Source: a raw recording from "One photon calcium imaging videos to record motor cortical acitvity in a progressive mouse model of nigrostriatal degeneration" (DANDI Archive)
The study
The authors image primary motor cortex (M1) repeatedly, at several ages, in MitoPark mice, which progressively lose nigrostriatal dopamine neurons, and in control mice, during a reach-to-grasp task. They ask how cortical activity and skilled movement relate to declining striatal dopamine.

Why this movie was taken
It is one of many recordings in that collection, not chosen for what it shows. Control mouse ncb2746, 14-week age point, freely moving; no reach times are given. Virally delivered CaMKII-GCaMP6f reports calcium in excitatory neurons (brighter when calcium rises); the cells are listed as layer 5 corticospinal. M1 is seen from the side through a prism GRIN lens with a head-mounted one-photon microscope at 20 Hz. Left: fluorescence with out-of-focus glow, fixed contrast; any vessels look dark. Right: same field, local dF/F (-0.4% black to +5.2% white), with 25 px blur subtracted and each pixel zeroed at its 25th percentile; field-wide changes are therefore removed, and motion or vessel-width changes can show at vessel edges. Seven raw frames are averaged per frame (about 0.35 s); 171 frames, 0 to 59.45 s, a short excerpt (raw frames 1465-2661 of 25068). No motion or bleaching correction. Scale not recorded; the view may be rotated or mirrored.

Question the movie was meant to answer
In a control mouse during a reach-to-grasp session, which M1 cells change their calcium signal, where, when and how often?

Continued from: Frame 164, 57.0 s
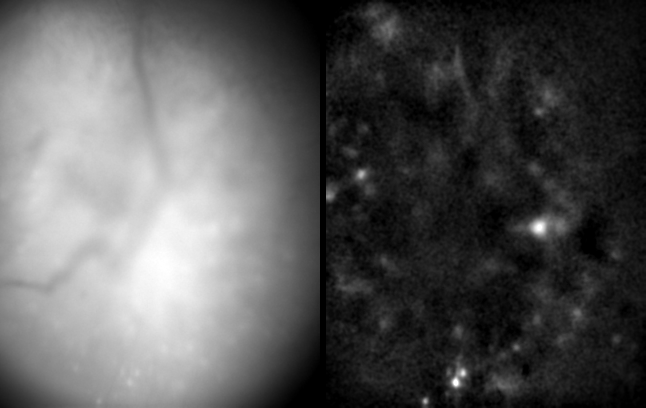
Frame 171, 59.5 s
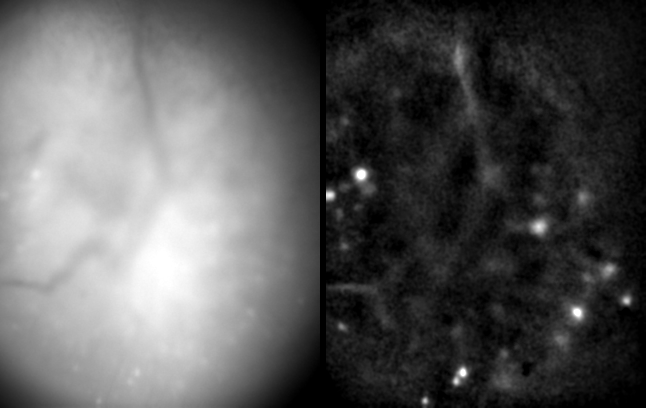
Corticospinal firing starts again in several separate cells as the excerpt ends, and some cells fire twice within about three seconds. The intense soma near the side group dims gradually to 59.1 s, then brightens in the same place in the last frame, 59.5 s, so a second burst about 2.5 s after the first probably reloads it with calcium.

Beyond the long vessel, one soma weakens until 58.1 s, jumps by 58.8 s and reaches the display limit by 59.1 s, also visible in raw fluorescence; its edge neighbour had brightened earlier. Between the side group and the sharp-source end, another soma climbs steadily from 57.4 s, while two neighbours farther out join at about 58.4-58.8 and 59.5 s, perhaps through shared drive with different delays. In the tight pair at the sharp-source end, the second cell dims to 58.1 s and then refires, so dominance passes back to it.

Both vessels brighten along their length while the tissue is displaced sideways, so brain motion, not firing, explains them. Across this minute, repeated bursts shift among sparse cells, but without reach times their link to movement stays untested.

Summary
Excitatory motor cortex neurons, listed as layer 5 corticospinal, carry cortical output to the spinal cord. Spiking admits calcium, which GCaMP6f reports until the calcium is cleared. Over this minute, sparse cells burst at different times and activity kept moving among them. Three mid-field somata, a side group and small sources at one end were bright at 0 s. The side group produced a strong, probably sustained burst at 8.0-11.2 s, fired together near 12.9 s and 28.7 s, and was recruited stepwise at 43.4-45.8 s. Between these episodes, activity was more scattered, as at 16-22 s and 30-32 s. Several cells fired again in the same place, including a mid-field cell at 32.2 and 36.0-37.1 s. Many events lasted one to several seconds, suggesting continued spiking. New bursts were still starting near 59 s. Total fluorescence, removed from the processed view, rose about 3% between 51.4 and 55 s; diffuse activity, focus or blood volume could explain it. Vessel flicker, as at 4.9 and 59.5 s, follows small sideways shifts of the tissue, so it is mainly brain motion.

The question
Partly. The movie shows which visible sources changed, roughly where and when: the side group (12.9, 28.7, 45.8 s), mid-field cells (0.0, 36.0-37.1, 45.8 s), cells beyond the long vessel (38.1, 51.8, 59.1 s) and those at the sharp-source end (21.0, 30.1-31.5, 59.5 s). The clearest repeaters fired about three to five times: one small source at the sharp-source end at 8.0, 24.5, 29.0, 35.3 and 39.2 s, one soma beyond the long vessel at 20.6, 39.2 and 51.8 s, and one beside the side group at 22.7, 25.5 and 40.6-42.3 s. Intervals ran from about 2.5 s to tens of seconds. Reliable rates for every cell are not available, because neighbours blur together, motion is uncorrected and only a minute is shown. Quiet tissue may hold silent, unlabelled or out-of-focus neurons. Without reach times, no event can be assigned to reaching, grasping or rest.

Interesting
1. Across the field, burst onsets were no more clustered in time than independently shifted copies of the same events, a test that detects about twelve sources starting together but not eight. Side-group neighbours became active together repeatedly, but started or stopped separately, and their joint onset near 12.6 s was only marginally beyond chance. They may share input while differing in threshold or local inhibition. In other mice, corticospinal cells fire in staggered order with little coactivation during a learned precise forelimb pull (PMC10175564), which resembles this but cannot be tested here. Confidence is low to moderate for the grouping, low for the cause. Motion-corrected source extraction over the whole session, aligned to reach video, would test it.

2. Event duration varied: one soma beyond the long vessel rose and began dimming within about 1.5 s (51.1-52.5 s), whereas the mid-field cell stayed near its peak from 46.2 to 47.6 s and took more than three seconds to dim. This may reflect different spike trains, or different calcium buffering and sensor expression. Confidence is moderate for the difference, low for its origin. Simultaneous electrical recording and imaging would separate these.

3. Thin lines joined active cells at the sharp-source end (19.9-21.0, 29.4-32, 45.8-53 s). The longest-lasting one brightened and faded with its cell more than with tissue motion, so it is probably a dendrite. In visual cortex, layer 5 trunks share most somatic calcium events, while many somatic events weaken along the dendrite (PMC6974354), so a line need not accompany every burst. Confidence is moderate. Registered two-photon imaging of sparsely labelled cells could trace the connections.

